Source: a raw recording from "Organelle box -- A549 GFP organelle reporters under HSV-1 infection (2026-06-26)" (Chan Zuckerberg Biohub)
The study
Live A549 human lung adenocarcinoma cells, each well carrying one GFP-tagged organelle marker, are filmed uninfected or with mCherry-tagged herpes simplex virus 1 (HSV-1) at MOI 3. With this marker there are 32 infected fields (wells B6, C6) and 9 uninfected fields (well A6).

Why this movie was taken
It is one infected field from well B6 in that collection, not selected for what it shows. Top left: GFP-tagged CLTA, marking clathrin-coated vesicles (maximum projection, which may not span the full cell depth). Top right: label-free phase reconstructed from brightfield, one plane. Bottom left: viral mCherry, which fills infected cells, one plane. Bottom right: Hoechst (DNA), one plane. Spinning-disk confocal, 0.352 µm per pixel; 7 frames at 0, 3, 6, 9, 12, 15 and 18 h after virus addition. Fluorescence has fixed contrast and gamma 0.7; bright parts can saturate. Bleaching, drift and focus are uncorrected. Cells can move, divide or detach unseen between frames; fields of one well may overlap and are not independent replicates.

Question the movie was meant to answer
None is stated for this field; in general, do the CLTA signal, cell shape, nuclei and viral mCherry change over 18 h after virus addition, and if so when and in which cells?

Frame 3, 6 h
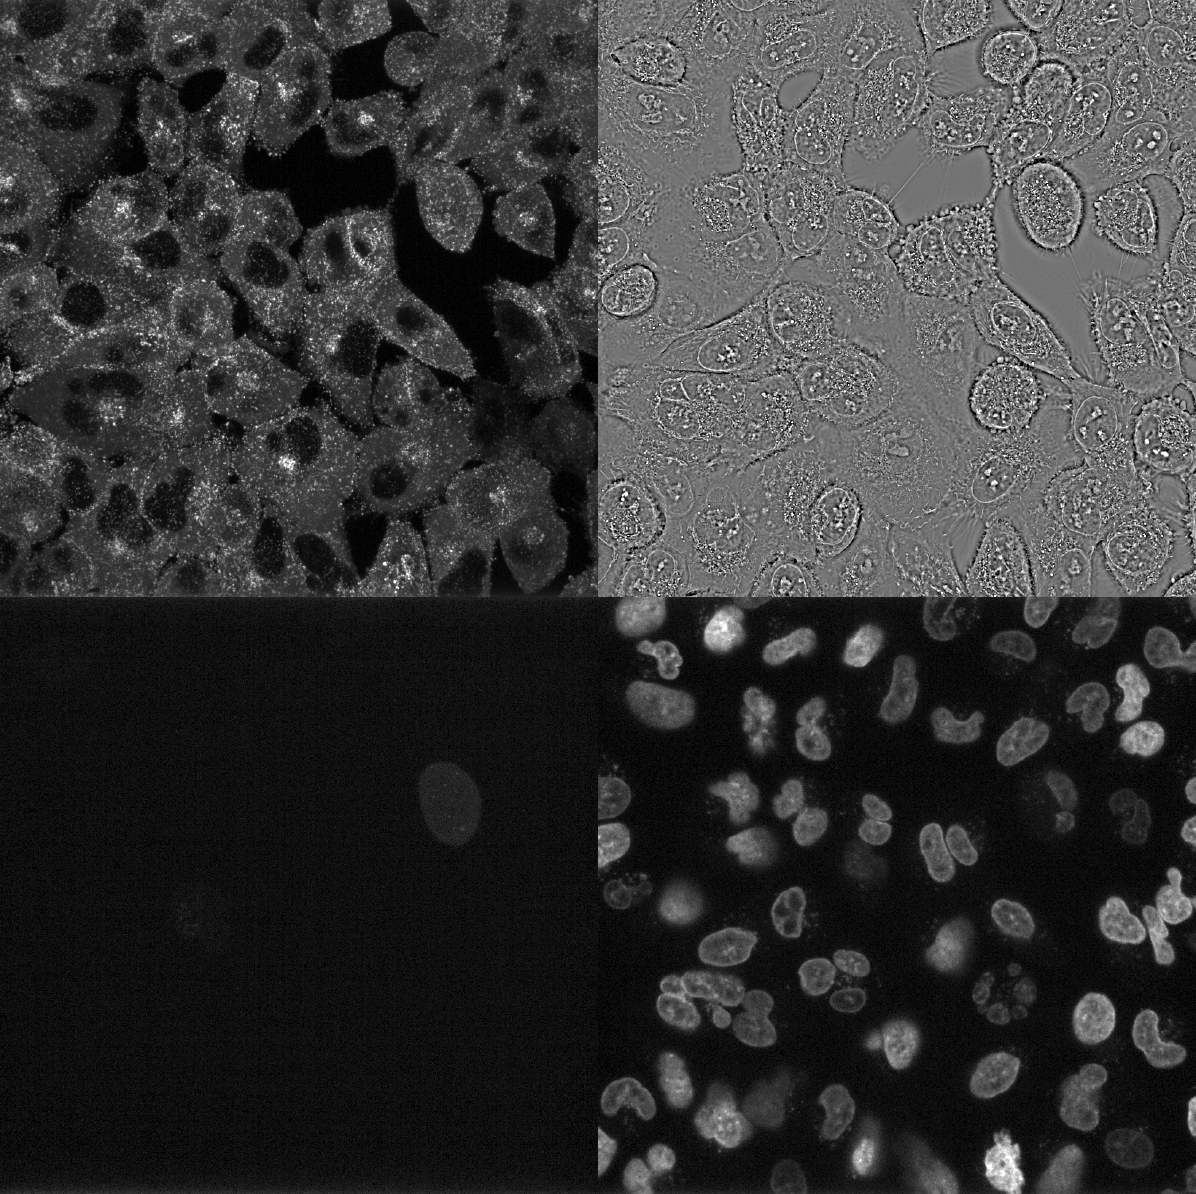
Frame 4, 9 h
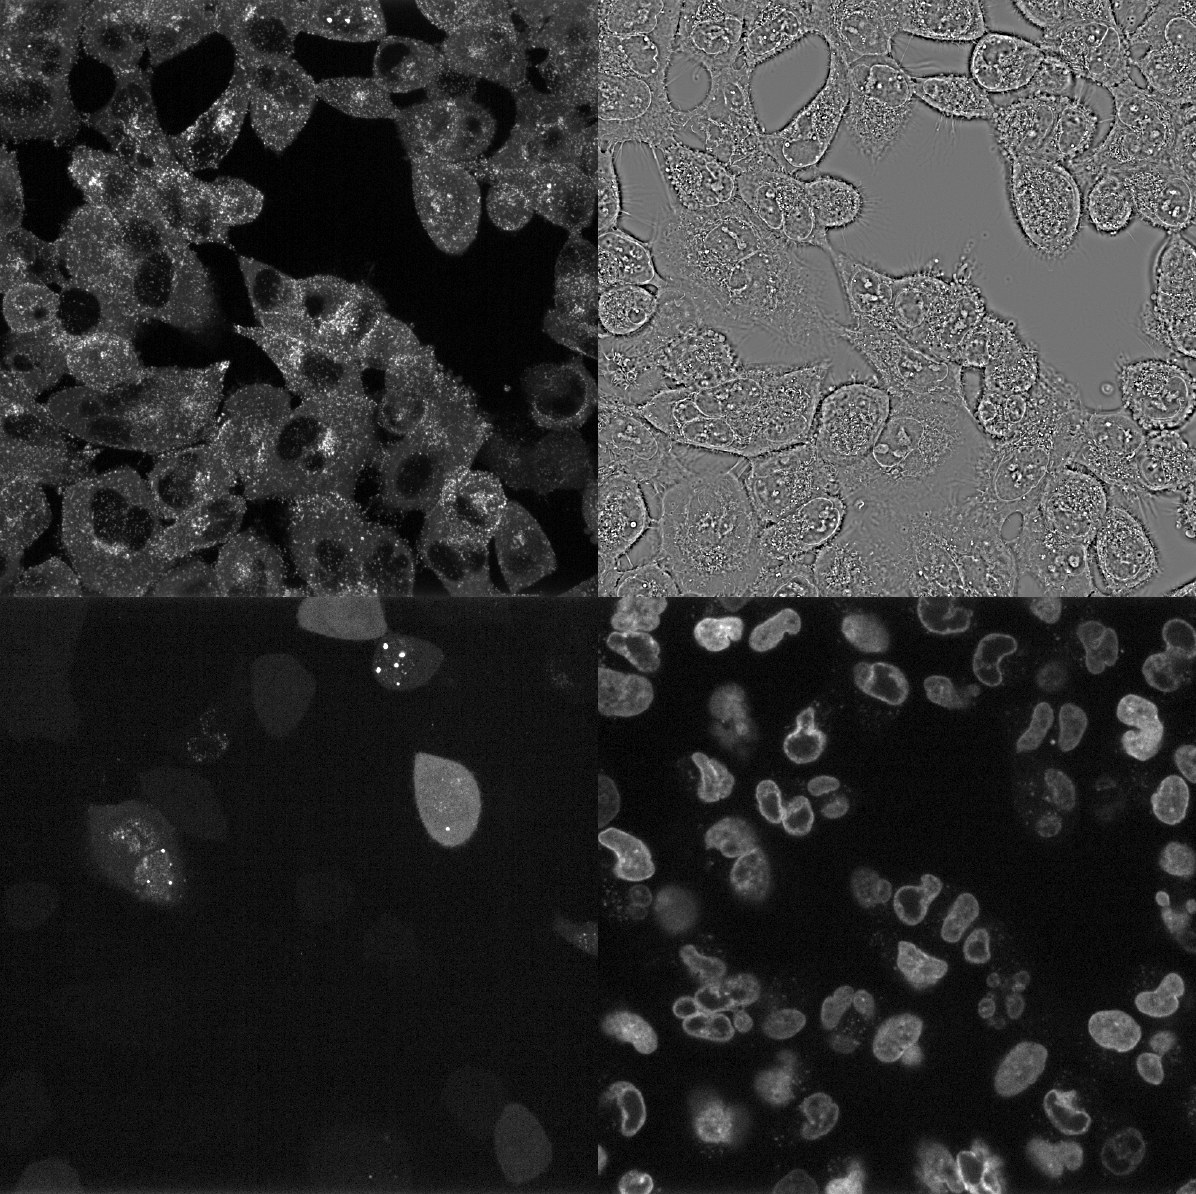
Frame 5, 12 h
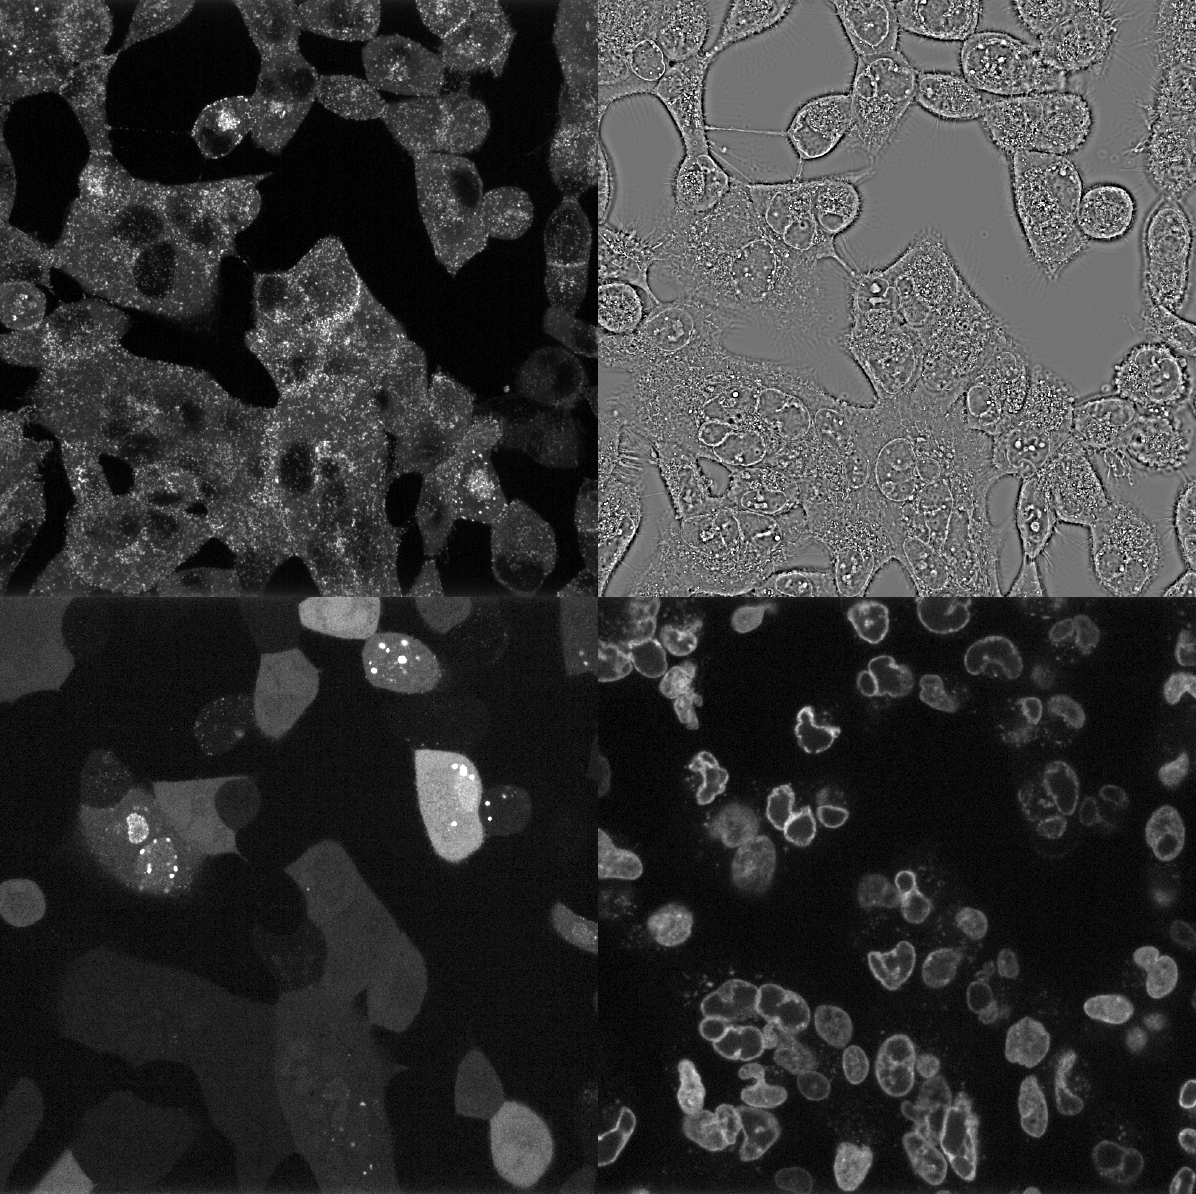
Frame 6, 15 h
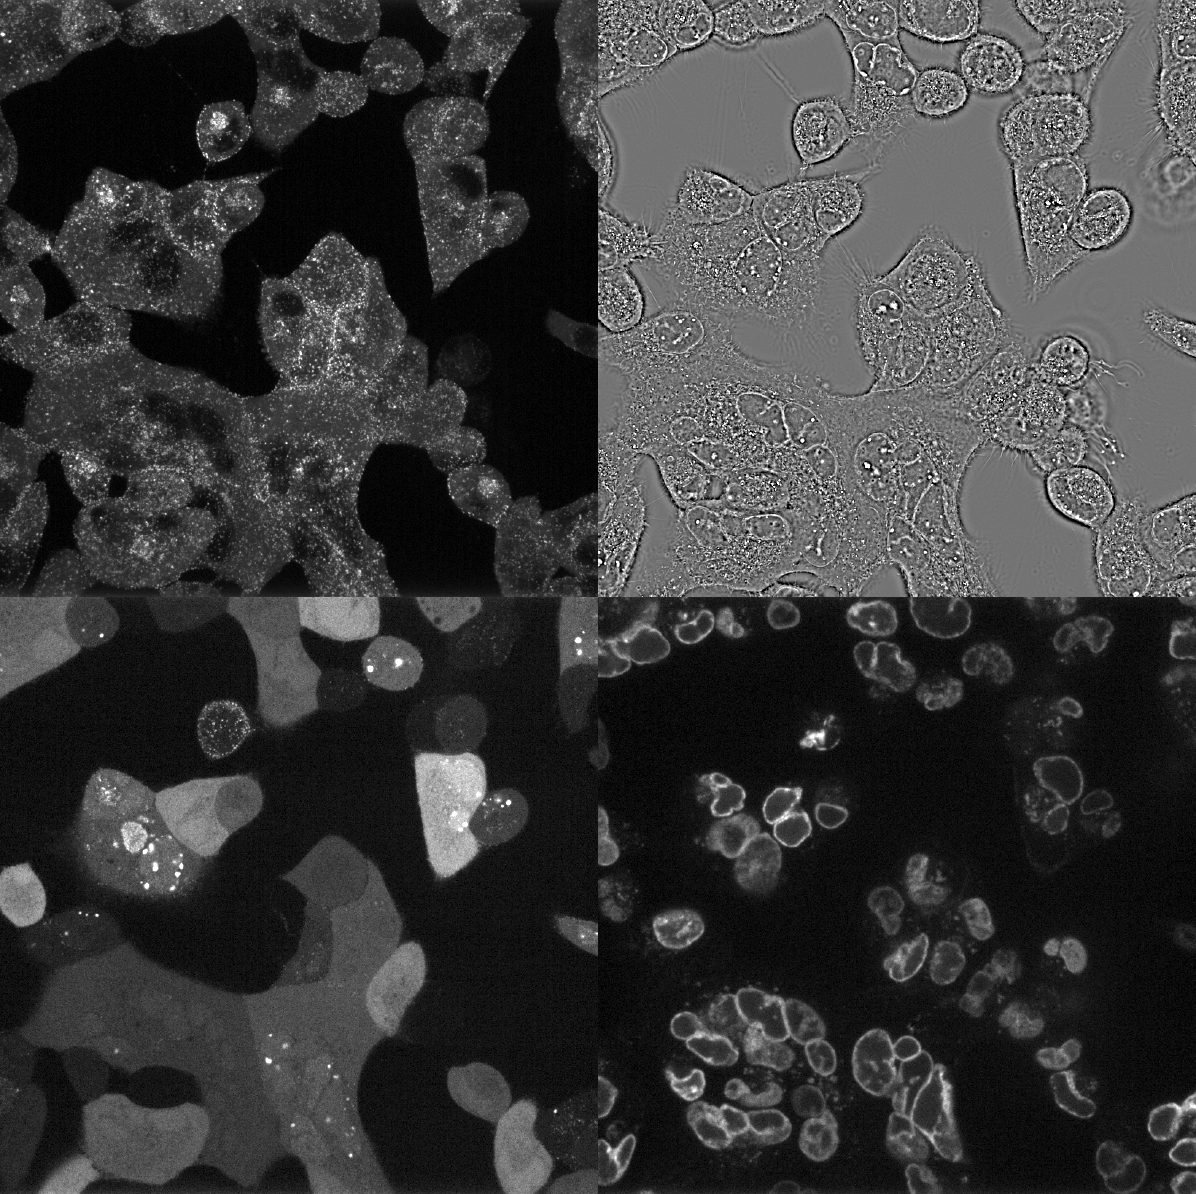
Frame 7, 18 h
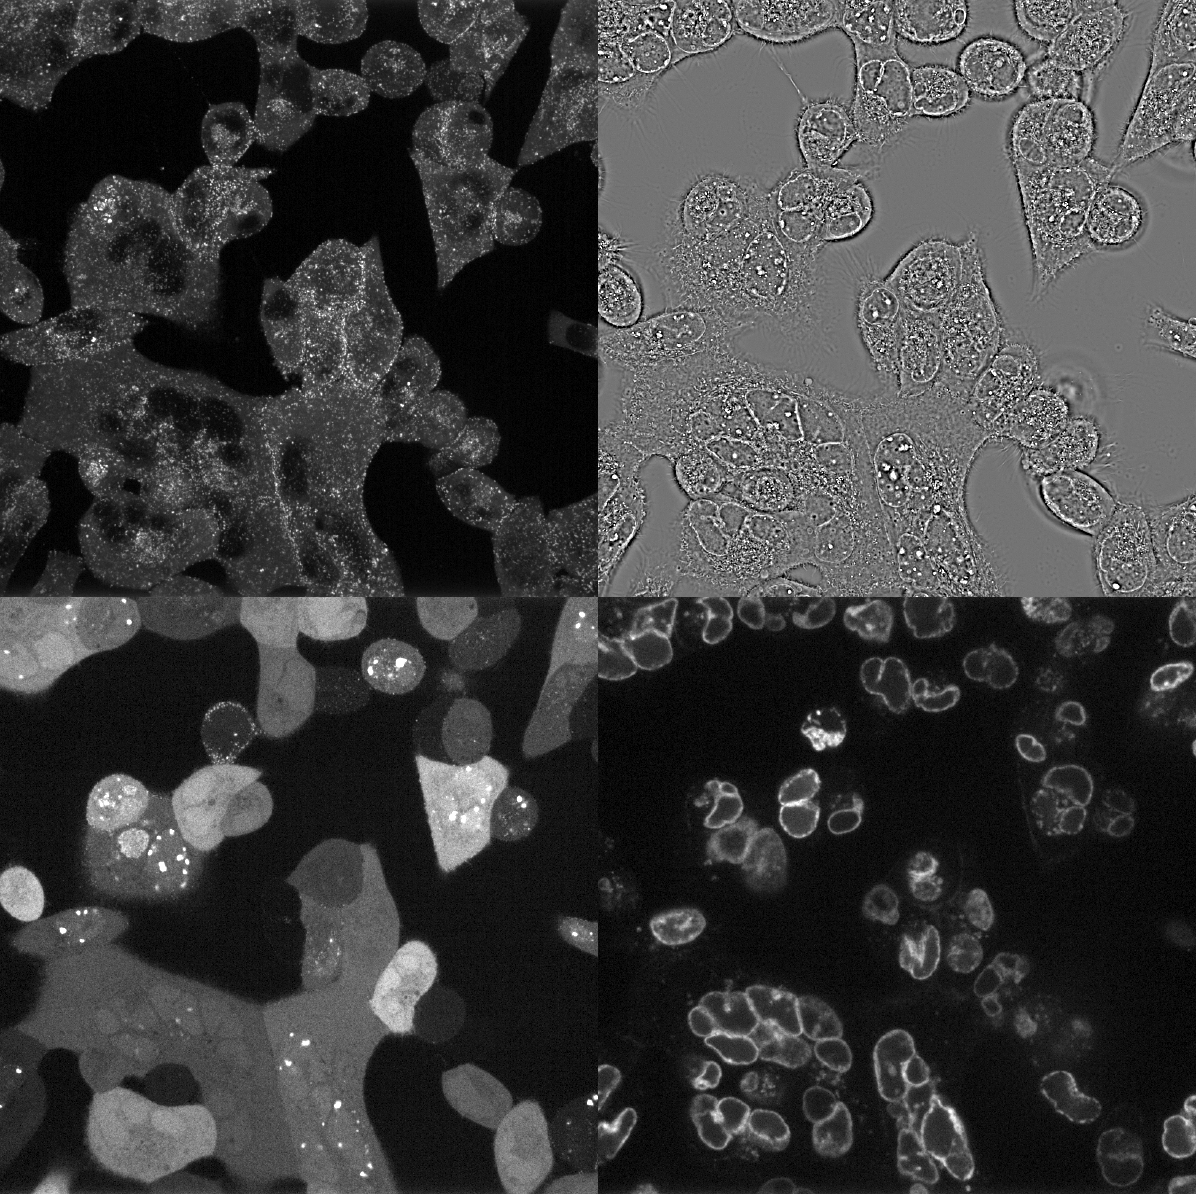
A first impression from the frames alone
Two nuclei in one apparent cytoplasm organise viral mCherry differently. Seen: both nuclear regions hold mCherry grains or puncta at 9 h. Afterwards one keeps a compact granular body in an enlarging chromatin-poor hole, and the other keeps separate bright foci near its margin without a clear rim. Known: replication compartments grow and merge inside nuclei. Inference: if the cytoplasm is truly shared, both nuclei receive the same proteins, so the difference must arise in each nucleus, for example from genome number, chromatin state or timing of genome arrival.

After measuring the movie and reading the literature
Touching nuclei in one infected cell look different
In one herpes-infected cell body, two touching nuclei arranged red viral signal differently for at least six hours, but they probably came from two cells, only one of which was visibly red at 6 h, so they did not share the same history.

Tests missing. Fusion was not tested by bleaching, depth cannot be checked because the record gives only single red and DNA slices, and nuclear identity from 6 to 9 h is judged by eye; automatic matching was indecisive and partly against it.

What is seen. In one cell left of the bare area, two touching nuclei lie in what looks like one cell body. At 9 h both contain red grains. By 12 h they differ. The upper nucleus gathers red into one granular body, growing from about 63 to 86 µm2 by 18 h; at 15 and 18 h, but not 12 h, it lies in a region with about a third less DNA stain. The lower nucleus carries seven or eight separate foci and no DNA-poor hole. Total red is similar, with saturation making the lower nucleus a minimum. The lower nucleus's foci coincide with phase-bright grains, so they may be another kind of structure from the upper body. The first reader's description holds for the imaged plane.

What it means. The reader argued that a shared cytoplasm gives both nuclei the same proteins, so the difference must arise in each nucleus. At 6 h, however, two separate cells lie nearby: one red with a grainy, chambered nucleus, one at background (19.1 against 13.8 grey levels; standard errors about 0.13). Most likely the red cell supplied the lower nucleus and the dark cell the upper, and they fused by 9 h. Red along the cytoplasm past both nuclei shows no step like that at the upper neighbour's border (0.16-0.37 against 0.45-1.35 log2), although some lower-side patches are dimmer. Unequal timing is ordinary: onset differs between HSV-1 infected cells by over 3 h (PMC5671993). That paper also attributes most variation to events inside the nucleus, so the reader's idea stays possible. Timing alone is not a full answer, since the later nucleus makes the larger replication-like body.

Could the imaging make it? Partly. The upper nucleus is out of phase focus at 12-18 h and the lower lacks a DNA rim, so different section heights may exaggerate the contrast. Projection is not involved, since only GFP is projected.

Repeats. One hand-picked multinucleate cell in each of two of three further infected movies has one broadly red nucleus beside nuclei with foci or small patches. They resemble this case without matching it, and an automatic count failed on the main pair.

Known work. Growing, merging compartments (PMC6546242) and tag-induced nuclear aggregates (PMC3432071) are described. What is left is one traced cell whose two nuclei did not come into step.

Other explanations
1. One optical section cuts the nuclei at different heights (about 20% as main cause, likely contributing). For: single planes; U loses its phase outline at 12-18 h while L's is sharp; L lacks the Hoechst rim of other nuclei, as a grazing section would. Against: layouts persist for 3 frames with similar total red. Not excludable with these data.
2. One originally binucleate cell with nucleus-intrinsic differences, the first reader's idea (about 10%). For: discordant nuclei occur in cells already multinucleate when examined; PMC5671993 concludes that most timing variation between cells stems from events inside the nucleus. Against: two separate cells with unequal red at 6 h account for both nuclei.
3. No fusion; apposed or overlapping cells (about 15%; unequal history still holds). For: dimmer L-side patches, a visible phase line between nuclei at 9 h (which may be the nuclear rims), no bleaching test. Against: no internal step like the upper neighbour's border.
4. Division of A between 6 and 9 h (under 5%). Against: both nuclei are large at 9 h (146, 178 µm2, hand-fitted ellipses), and B would be unaccounted for.
5. L foci cytoplasmic or lysosomal: most lie within L's phase outline, but several touch the rim and similar phase grains lie outside; not excluded for individual foci.
6. Saturation: affects focus brightness, not their separation.

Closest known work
Nearest opened: PMC6546242 (passages), review of HSV replication compartments. Same: they grow, move and merge, few genomes found them, and compartments within one nucleus differ. Differs: one nucleus, not two in one cytoplasm.
PMC3432071 (opened, passages): tagged capsid protein VP26. Same: separate nuclear aggregates that are not replication compartments, a possible identity for L's foci. Differs: known tag, fixed cells, no paired nuclei.
PMC5671993 (opened, passages): mCherry HSV-1 at MOI 5, onset differs by more than 3 h between cells; main variation attributed to events within the nucleus. Same: the A/B asymmetry. Differs: separate Vero cells, nuclear-targeted reporter.
PMC7948757 (opened, passages): MOI 3 cells at widely different stages at one time. Differs: compares cells.
Abstract only: PMC5138200 (genomes initiating per cell), PMC5378911 (compartment and marginal chromatin). Not available: PMC2346754.
Left as new: paired nuclei in one apparent cytoplasm keeping distinct layouts after a likely fusion, in one traced cell.

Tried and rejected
Automatic Hoechst rotation matching, 6 to 9 h: indecisive and partly against my assignment.
Automatic census of adjacent nuclei: 17 of 93 pair-frames discordant, but it fails on the main case, so unusable.
Hoechst enrichment in L foci: medians 1.15-1.46, mostly inside control scatter.
Median plus 4 MAD threshold: found nothing in U at 15 and 18 h because the body fills much of the nucleus; Otsu finds it.
Cytoplasm patches: vary with thickness and were dimmer on the L side. 'Right border' profiles were misplaced.
Fusion history in C_6_4, 3-9 h: nuclei not matched with confidence.
No hit for paired nuclei in HSV syncytia; open titles and abstracts only.

